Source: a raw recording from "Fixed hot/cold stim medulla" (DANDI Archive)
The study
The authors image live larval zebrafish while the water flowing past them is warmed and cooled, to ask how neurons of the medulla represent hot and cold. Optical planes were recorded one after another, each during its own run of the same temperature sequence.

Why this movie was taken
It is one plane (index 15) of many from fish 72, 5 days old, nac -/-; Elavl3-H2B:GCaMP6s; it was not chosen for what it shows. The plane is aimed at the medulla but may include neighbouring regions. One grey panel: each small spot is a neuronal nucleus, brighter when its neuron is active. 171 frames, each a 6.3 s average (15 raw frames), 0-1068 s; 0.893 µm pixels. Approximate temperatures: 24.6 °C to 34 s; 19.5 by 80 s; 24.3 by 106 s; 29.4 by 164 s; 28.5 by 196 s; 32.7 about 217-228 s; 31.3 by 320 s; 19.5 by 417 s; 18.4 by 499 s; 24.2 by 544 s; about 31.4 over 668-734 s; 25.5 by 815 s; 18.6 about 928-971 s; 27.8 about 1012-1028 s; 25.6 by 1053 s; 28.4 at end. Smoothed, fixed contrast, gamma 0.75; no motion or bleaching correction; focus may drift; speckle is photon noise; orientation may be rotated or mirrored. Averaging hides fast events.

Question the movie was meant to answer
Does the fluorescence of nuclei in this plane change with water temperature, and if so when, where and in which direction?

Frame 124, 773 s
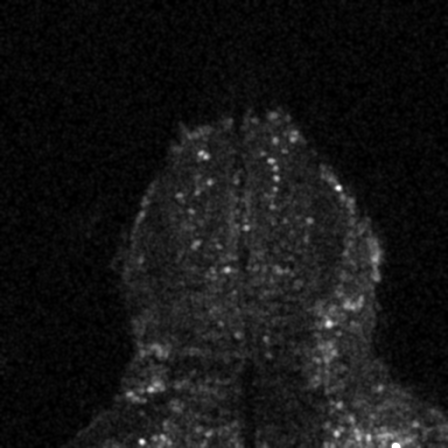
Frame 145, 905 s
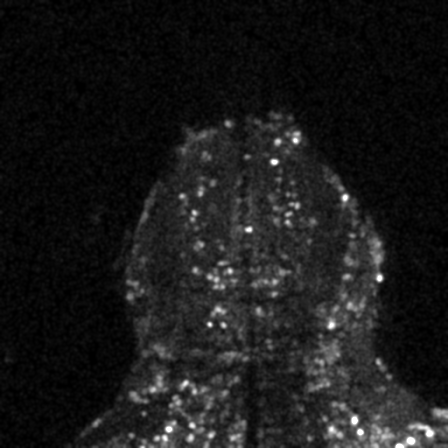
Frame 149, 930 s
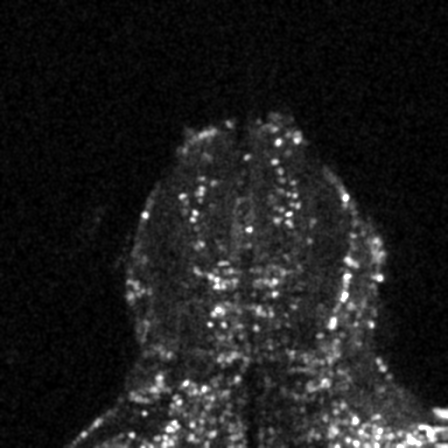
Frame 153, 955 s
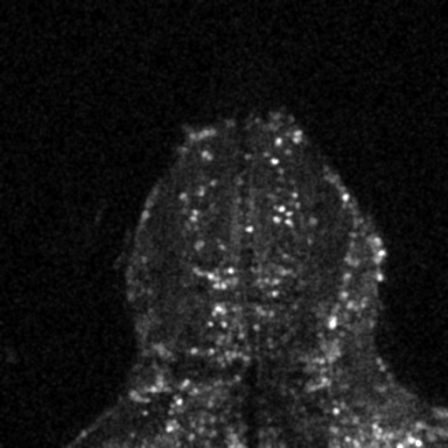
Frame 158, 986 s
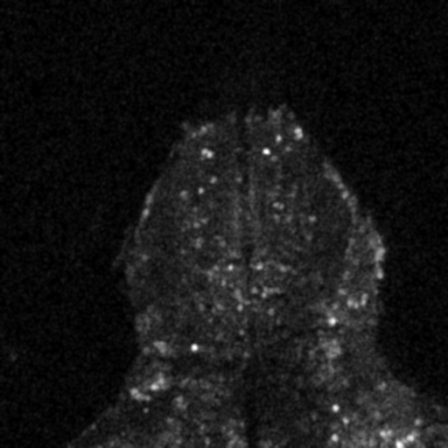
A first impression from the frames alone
Column neurons follow the cooling, its pause and its resumption. Frames: column nuclei form clear chains by 773-792 s while the water is still warm, weaken by 854 s when cooling slows to a drift near 25 °C, and several brighten again by 905 s after cooling resumes. They also rose early in the previous cooling (346-364 s). This built-in pause separates falling temperature from low temperature better than anything else in the movie. Inference: rate-sensitive or adapting cooling cells. One chain does not fully return, so there may be subtypes.

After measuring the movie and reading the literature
Cooling cells dim at a pause; focus confounds
Cells in a young zebrafish's hindbrain light up as water cools, and about a third of those counted in the columns dim when cooling nearly stops and brighten when it resumes, but the imaged plane shifts in the same rhythm, and at matched focus only two of 20 cells still clearly dim.

The test that matters went mostly against the proposed interpretation. At matched estimated focus, the 20 early-responding column ROIs average 0.33 during cooling and 0.31 during the pause; 7 are no brighter in cooling, and only 2 exceed a 1.5-fold difference.

What is seen is real in the pixels. As water cools from 31 to 25 °C, nuclei in columns beside the hindbrain midline brighten while it is still warm. Ten of 29 responsive column ROIs then dim as cooling slows near 24.5 °C and brighten when it resumes (images). The left column goes 0.44, 0.26, 0.50; two chain nuclei go 0.48, 0.11, 0.20, an incomplete return. An early rise also occurred in the previous long cooling.

The pause argues against absolute temperature alone (median R2 0.15) but does not isolate rate. The imaged section moves with the thermal ramps: inactive texture in four agreeing regions follows filtered cooling rate at r = -0.89 and dips in the pause as the cells do. It predicts column traces at least as well as rate in 45 of 53 ROIs, the reader's own refutation condition. In two other planes of this fish the hot-cold displacement is comparable to a plane step. Matching has its own bias: cooling frames lie on the rising phase and pause frames on decay, so a rate effect in slow nuclear calcium could be hidden. Hence "cannot tell" for the columns as a group.

Activity is still needed to explain some of the picture. A rostral nucleus stays bright through the pause while chain nuclei near it almost vanish, and lateral neighbours silent at 26 °C become among the brightest near 20 °C. ROIs 30 and 42 stay two to three times brighter in cooling than in the pause at matched focus. They might be warm-range cooling cells, but an adjacent bead has the opposite preference, and inactive texture nearby changed between the two coolings, so local tilt is open.

The raw pattern recurs in four of five other movies, but so does the focal movement, and there 5/27, 35/145, 34/152 and 13/74 early responders pass the matched criterion. Fish 88, which first looked like an exception, is not clean.

The nearest opened paper, a review, already places fast-adapting thermal features downstream of non-adapting zebrafish sensory neurons; axial motion is a documented source of altered two-photon traces. No source paper was found. Averaging or contrast could not make the dip; uncorrected single-plane imaging could. Mechanism is untested. A red nuclear marker or volumetric recording across the same ramps would decide it.

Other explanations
1. Pure displacement, no activity change. For: r -0.89 with rate; in planes 5 and 6 hot plane 6 matches plane 5 at 25 °C (0.58) as well as itself at 25 °C (0.60), and plane 5 slips back toward its 25 °C texture in the pause (0.60→0.74). Against: opposite behaviour of close neighbours. About 15%.
2. Rate-sensitive or adapting cells throughout the columns (first reader). For: raw dip in 10/29; left column brighter in cooling than hold in the two deeper focus bins (0.71 v 0.51; 0.50 v 0.38). Against: no difference in the shallower bins (0.34 v 0.33; 0.24 v 0.21); 18/20 fail at matched focus; chain recovers only partly although resumed cooling is slightly faster (0.093 v 0.072 °C/s from the stimulus table). About 15%.
3. Absolute temperature alone. Against for columns: R2 0.15, rise at 28-26 °C. For some right lateral cells it fits well (ROIs 11, 15: 0.80, 0.72). Under 5% for the group.
4. Local tilt or roll following temperature. Lateral shift tracks temperature; inactive texture around the right chain differs between early and resumed cooling (0.67, same-epoch ceilings 0.86 and 0.92). It could explain the apparent swap between chain and lateral cluster; not excluded.
5. Bleaching, clipping, splice: cells re-brighten; clipped pixels 0.05%, though ROI 4 clips.

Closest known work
Nearest: PMC11105118 (opened, passages read), a review saying zebrafish sensory neurons for innocuous temperature are non-adapting over tens of seconds and fast-adapting features are computed later in the circuit (its ref. 65, not opened). Same: adapting central thermal responses. Left as new: at most, two medullary chain nuclei that dim in a cooling pause at matched focus.
PMC9946826 (opened, passages): transient and sustained cool cells in mouse cortex, cooling coded as change. Differs in species, region and timescale.
PMC7318612 (opened, passages): axial shifts of several microns alter two-photon traces and apparent correlations. Same confound; differs in mouse, synapses, locomotion.
PMC12151342 (opened, passages): zebrafish temperature behaviour; no imaging of these cells in the passages seen.
PMC10624821 (not opened, abstract): Drosophila thermal ON responses independent of absolute temperature.

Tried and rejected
Against my earlier reading:
- Group-level rate effect at matched focus: failed, 2 of 20.
- Whole chain as one warm-range type: failed, only 2 of 7 hand-placed beads show it clearly.
- Fish 88 as a focus-free exception: rejected; its surrogate does relax, at about frame 141 (-1.11 to -0.50), near the cells' minimum, and 13/74 pass at matched focus.
- Background texture as proof of no local motion: failed.
Methods: first extraction ran out of memory (redone in 10); left-outline focus measure dropped (2% of variance); tip brightness flat on the cold side. The surrogate may contain some neuropil signal, which would make matching over-strict.
Could not be run: red structural channel, z-stack, ramps of different speed at fixed temperature, neighbouring planes 14 and 16.
Processing: 6.3-s averaging, 1.3-px smoothing and fixed contrast cannot create a dip lasting about 60 s; they hide fast events. Single-plane imaging without axial correction can create it, and is the main concern. One trial per plane.

